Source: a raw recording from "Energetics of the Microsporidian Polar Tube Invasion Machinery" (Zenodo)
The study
The authors film live spores of the microsporidian Anncaliia algerae in a polar tube firing (germination) assay. The medium contains 0, 0.5, 1, 2, 3 or 4% methylcellulose, which raises its viscosity. The collection has many numbered spores per condition, so that spores can be compared across viscosities.

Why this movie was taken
It is spore 3 of the 0% methylcellulose control. One greyscale channel of high-speed transmitted light (exact contrast method uncertain); there is no fluorescent marker, and brightness reflects refraction and focus. The spore of interest starts at the bottom; other objects may be in view. 341 frames, 7.59 ms apart (about 132 per second), 0 to 2.58 s; field 12.2 by 51.7 µm, 0.0762 µm per displayed pixel. Time 0 is only the clip start; the germination trigger, its timing and the temperature are not known. The authors digitally straightened the strip (per the file name), presumably along the tube path, so true curvature is lost and nearby objects may be distorted. Solid black areas are padding. Frames were lightly smoothed, enlarged 2x and contrast-adjusted to boost faint detail.

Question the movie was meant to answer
In medium without thickener, does the spore at the bottom fire a polar tube during the clip, and if so when, how fast and how far, and does anything else about the spore change?

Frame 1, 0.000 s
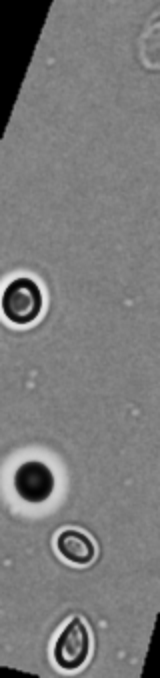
The spore at the bottom is a dormant *Anncaliia algerae* cell, or one on the verge of firing. It is about 4 µm long and still refractile, with a dark wall outline and bright halo, so its wall and dense contents appear intact. From other work, a rigid chitin and protein coat encloses the infectious sporoplasm, a posterior vacuole, a lamellar polaroplast and a coiled polar tube anchored at the apex. On germination, pressure is thought to build, probably through water influx. The tube then bursts through the thin apical wall and everts, lengthening at its tip to many times the spore's length, and the sporoplasm travels through it toward a host cell. Driving fluid and tube through such a narrow channel dissipates energy, and the study varies external viscosity to ask where; this thickener-free spore is the baseline.

No tube is visible yet, and the close-up shows clear medium just ahead of the apex. The spore is teardrop-shaped, its narrow end facing along the strip. That end is probably the apex, and its point might be an early bulge of the anchoring region, although straightening could exaggerate it. The oval neighbour also looks intact, as does the ringed one farther away; the pale outline at the far end may be an emptied spore. They offer comparisons in the same medium.

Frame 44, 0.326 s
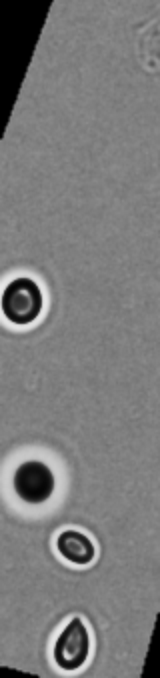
The spore has not fired: over this third of a second no tube leaves its narrow end, and its outline and dark, refractile body hold steady, so the wall still seems to be containing the sporoplasm and coiled tube. Any pressure rise need not show, because a stiff chitin coat could carry it with little swelling. The frames cannot distinguish a spore being primed from one that is simply dormant.

The point at the presumed apex keeps its shape without lengthening. In other *A. algerae* recordings, a tube that has begun to evert extends within a second or so, so the point is probably a standing feature of this spore, or a stalled early bulge, rather than a tube on its way out.

The oval neighbour's darker, simpler interior is not a response, since the other spores and nearby specks change together, mostly by 0.17 s, as a focus shift would produce. The pale body at the far end stays weakly refractile, consistent with an emptied spore.

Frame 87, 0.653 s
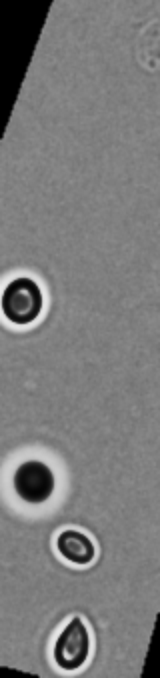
The spore is still holding its charge: no tube emerges from the narrow end through 0.653 s, and its wall outline and refractile interior stay as they were. The pointed apex has now kept its shape for about two-thirds of a second. In other *A. algerae* recordings, much of a tube's extension fits within such a time, so this strengthens the reading of a standing feature over a tube already on its way out.

The neighbouring spores are equally quiet and the focus is steady, so an out-of-focus shift is unlikely to be masking a large change in the spore body. The medium along the expected tube path shows only noise. A loss of contents should eventually make the spore less refractile, and there is no sign of that. The frames still cannot tell dormancy from a slow, hidden rise in pressure behind the stiff coat.

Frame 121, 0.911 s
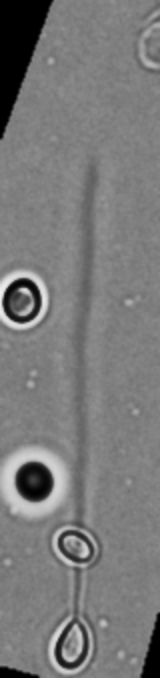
The spore has germinated: its narrow end is the apex, where the bright rim opens at about 0.676 s and the polar tube protrudes by 0.683 s. The tube starts slowly, about 1 µm out at 0.698 s and 2 µm at 0.736 s, then accelerates. It is roughly 10 µm long at 0.827 s, 19 µm at 0.865 s and 35 µm at 0.911 s, so the last stretch averages about 350 µm/s, near the 300 µm/s reported for this species (PMC10468886). Pressure released through the opened apex probably drives eversion, and the slow start may reflect the wall or anchoring disc giving way.

The tube crosses the oval neighbour without displacing it, so it probably passes above or below. Its far part looks broad because it is out of focus, and it sways sideways, as a flexible tube would.

The spore keeps its size and outline. Its paler interior is shared by its neighbours, so focus drift explains it better than emptying. The apical point held its form until the tube emerged beyond it and keeps it now, so it is a standing part of the coat's shape that marks the exit site, not an early bulge.

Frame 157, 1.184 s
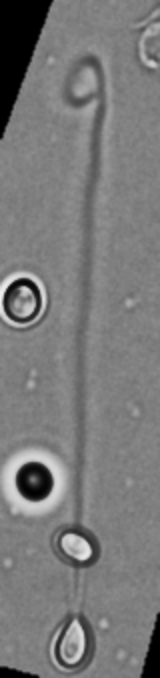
The polar tube is still everting but now running out of drive, and its far end curls back instead of advancing straight. Along its curves the tube measures about 41 µm at 0.956 s, 44 µm at 1.002 s and 46 µm at 1.047 s. It then creeps to roughly 49 µm by 1.184 s, so extension falls from about 350 to a few tens of µm/s. The tip runs against the padding from about 1.07 to 1.14 s, so its length cannot be followed there.

Falling spore pressure, a dwindling reserve of uneverted tube, or more friction in a longer channel could each explain the slowing. The shaft hardly moves while the distal few micrometres bend sideways, fold back and form a loop. Buckling against drag could do this, but a built-in curl is at least as likely: other spores in the same thickener-free medium curl at this stage, and *A. algerae* tubes are known to end in a J-shaped hook (PMC10468886).

No sporoplasm droplet is visible at the tip. The spore keeps its size. Its late brightening is shared by the unfired oval neighbour, so much of it is focus, but its centre brightens less than the neighbour's, which may hint at a real difference in contents.

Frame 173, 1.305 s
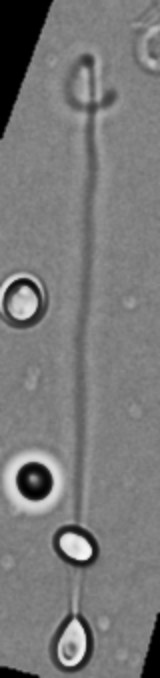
The polar tube is still extending, but only slowly, and new length goes into its curled end instead of reaching farther from the spore. The free tip reaches the shaft by about 1.21 s, crosses its projected path, and by 1.305 s projects roughly 1.5 µm beyond it. This implies roughly 10-20 µm/s, continuing the late slowdown, and a total near 51 µm. The loop's turn stays at nearly the same distance from the spore while the loop narrows and the distal shaft shifts sideways by about half a micrometre. The dark spot at the turn suggests that the loop is rotating out of the image plane.

The tip looks slightly thicker, but no separate sporoplasm droplet is visible.

The spore's wall keeps its shape. A small ring in its posterior half, faint at 1.184 s, is now clearer and could be the posterior vacuole or remaining contents. Unfired neighbours brighten too, so focus contributes and the ring does not show when emptying occurs.

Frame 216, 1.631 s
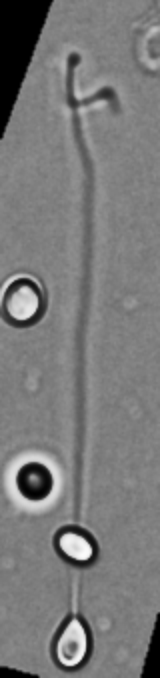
The polar tube is now close to the end of its extension: length creeps into the curled end while that end settles into a new shape. The distal shaft swings sideways by about 1.4 µm until it overlies the returning limb of the loop, so the loop collapses to a single line in projection. The arm beyond the crossing therefore lengthens mostly because the shaft moves away from it. After about 1.525 s a faint hook, roughly 1.5 µm long, appears at the arm's end and points back toward the spore. Either the tip is still everting at no more than a few µm/s, or an out-of-plane segment is rotating into view.

The dark knob at the arm's end probably marks tube running along the optical axis, since it persists as a bend once the hook appears. That makes the earlier "thicker tip" unlikely to be emerging sporoplasm.

The proximal shaft stays put, and the spore keeps its size and internal ring, so no further emptying is visible.

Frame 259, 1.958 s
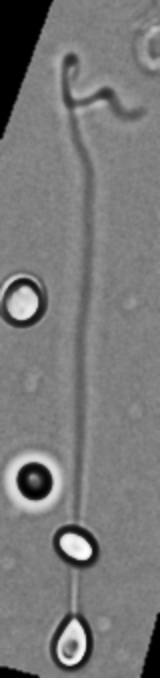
The polar tube is still everting at its tip, so my earlier choice between slow eversion and rotation into view now leans toward eversion. Beyond the dark knob, the hook grows from about 1.7 µm to 3.7 µm by 1.958 s, averaging about 6 µm/s and tens of times slower than the fast phase. The knob and the arm leading to it hardly move while the hook swings outward and its free end curves away from the shaft. That fits new wall being added at the tip beyond a nearly stationary older tube, although tilt still affects the projected length. The total is probably around 55 µm.

Residual pressure probably drives this crawl, with the distal tube bending passively. From about 1.79 s the returning limb separates slightly from the shaft near the turn, so the loop is reopening in projection.

The tip carries no visible sporoplasm droplet, and the spore keeps its size and internal ring. Cargo passage therefore remains undemonstrated.

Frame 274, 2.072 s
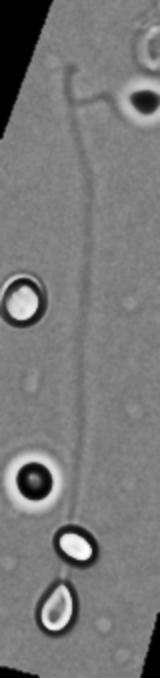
The spore has delivered its cargo: a dark droplet, almost certainly the sporoplasm, emerges at the free end of the hook between 1.989 and 1.996 s, about 1.3 s after firing began. Just before, the hook lengthens faster, from 3.6 to about 4.2 µm between 1.958 and 1.989 s, so a last push precedes release. The droplet grows from roughly 1 to nearly 2 µm by 2.027 s, then becomes a denser haloed body that reaches the image edge. Growth in place at the tip argues against a drifting particle. The dark, haloed sphere near the oval looks similar and could be a sporoplasm released earlier by another spore.

As the droplet fills, the whole shaft loses about half its contrast, mostly between 2.02 and 2.07 s, probably because dense cargo has left it. The tube also shortens. The spore first jerks forward by about 0.15 µm between 1.966 and 1.981 s, slightly before the droplet is visible, and is drawn about 2.6 µm in all, more than half of it after 2.049 s; the distal turn moves back about 0.7 µm. Elastic recoil as pressure falls and cargo leaves could explain this.

The spore tilts, and a dark region spreads inside it, while unfired neighbours stay unchanged. Unlike the earlier brightening, this probably reflects emptying, although tilt contributes.

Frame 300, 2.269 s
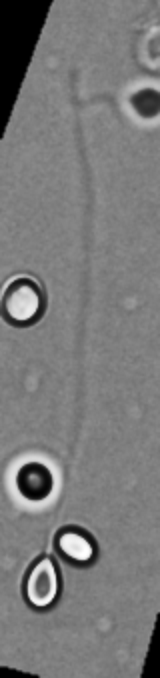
The emptied spore is now being reeled in by its own tube, more slowly than at first. Its apex travels about 1.3 µm by 2.102 s (roughly 40 µm/s), then only 1.2 µm more by 2.269 s (about 7 µm/s), in uneven steps: about 0.5 µm between 2.14 and 2.17 s, then almost nothing until 2.20 s. The distal turn retreats just 0.2-0.3 µm, so the tube shortens by about 2 µm while the light spore swings sideways around the unmoved oval neighbour. Shortening after cargo release is also known in other microsporidia (PMC10931468). The steps suggest elastic tension working against friction as well as drag.

The spore has settled upright with an even, medium-grey interior, while the unfired oval stays bright. The persistence of that change after the tilting ends strengthens the case for emptying: watery fluid has probably replaced dense cargo. Its wall keeps its size, as a stiff coat should.

The sporoplasm stays attached at the tube tip, its near side drawn to a point. It becomes taller and less dark, probably by rounding or swelling, though a focus change is possible and the image edge crops it.

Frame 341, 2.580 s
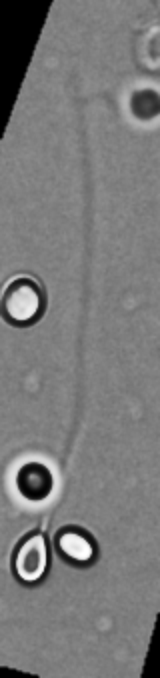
The emptied spore is still being pulled along its tube, in jerks rather than a smooth decay. Its apex advances about 1.2 µm by 2.375 s, nearly stops until 2.512 s, then moves another 0.4-0.5 µm by 2.535 s. The average, about 6-7 µm/s, almost matches the previous interval, so the pull has not run down. Pauses and slips suggest that residual tube tension works against intermittent adhesion to the coverslip or the oval neighbour. The distal turn shifts far less, so the tube probably keeps shortening, although its fading makes that end hard to measure.

The sporoplasm loses its drawn-out point and becomes rounder and paler, consistent with membrane relaxation and perhaps water uptake. The adjacent tube fades too, so movement out of focus could contribute, and release from the tip is not shown.

The spore's coat keeps its size and its darker core persists: the shell survives discharge, while the unfired neighbours stay unchanged.

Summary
A microsporidian spore stores a coiled polar tube and infectious sporoplasm behind a stiff coat. From other work, internal pressure is thought to evert the tube and drive the cargo through it. This *A. algerae* spore looked unchanged until its pointed apex fired between 0.676 and 0.683 s. The tube began slowly, accelerated to about 350 µm/s and reached 35 µm by 0.911 s. Extension then slowed sharply, to 46 µm at 1.047 s and about 51 µm at 1.305 s, as the distal part curled. The free end continued at a few µm/s until about 1.96 s (near 55 µm), probably by residual eversion, and advanced faster just before release. A refractile body, almost certainly the sporoplasm, appeared at the tip between 1.989 and 1.996 s, about 1.3 s after firing. The spore began to move forward within about 20 ms before that. The tube then faded and shortened, drawing the spore about 7 µm, around its unfired neighbour, by 2.580 s. The coat kept its size throughout, while the interior darkened, consistent with emptying.

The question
Yes, clearly: the bottom spore fires. It is intact at 0.653 s and has a tube by 0.683 s. The frames from 0.827 to 0.911 s show the fast phase, roughly 240 then 350 µm/s, and those from 0.956 to 1.958 s show the slowdown. Final length is only partly answered: about 55 µm along the curves, with a farthest reach of at least 45 µm near 1.07 s, where the tip meets the padding before curling back; the loop's turn then stays near 43 µm. Tilt, defocus, padding and straightening limit precision. The spore also changes: its interior darkens relative to unfired neighbours, most clearly after cargo begins to emerge (about 2.02-2.15 s), and it is pulled forward (about 1.97-2.580 s), without visible shrinkage. One spore cannot show how viscosity matters.

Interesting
1. The tube reels in its spore, in jerks, starting just before the cargo is visible. Shortening after cargo release is known in microsporidia (PMC10931468), but two other spores in the same medium move by only 0.2 µm or less. Which end yields may depend on how firmly the spore sticks. Movement is certain; tension against intermittent adhesion is moderately likely. Compare spores on non-adhesive and sticky surfaces, and track marks along labelled tubes to separate shortening from sliding.

2. Cargo emerges about 0.9 s after the tube has made most of its length, while the tip creeps and curls. Transit through a long, bent tube, or a tip that stays closed until eversion ends, could set this lag; a late-opening tip has been proposed to explain pauses of nuclei inside the tube (PMC10381864). The lag is clear, its cause uncertain. Label nuclei or sporoplasm membrane, and relate exit time to tube length and tip curvature.

3. The spore's centre matches its unfired neighbour until about 1.1 s, when most of the tube is out. By 1.3 s its posterior half is darker than the neighbour, then changes little until the dark region spreads around cargo exit. Contents may leave in two stages, or water may enter late. Confidence is low to moderate, because a focus shift coincides with the first change and tilt with the second. Quantitative phase imaging with a sporoplasm dye could time the loss of mass.

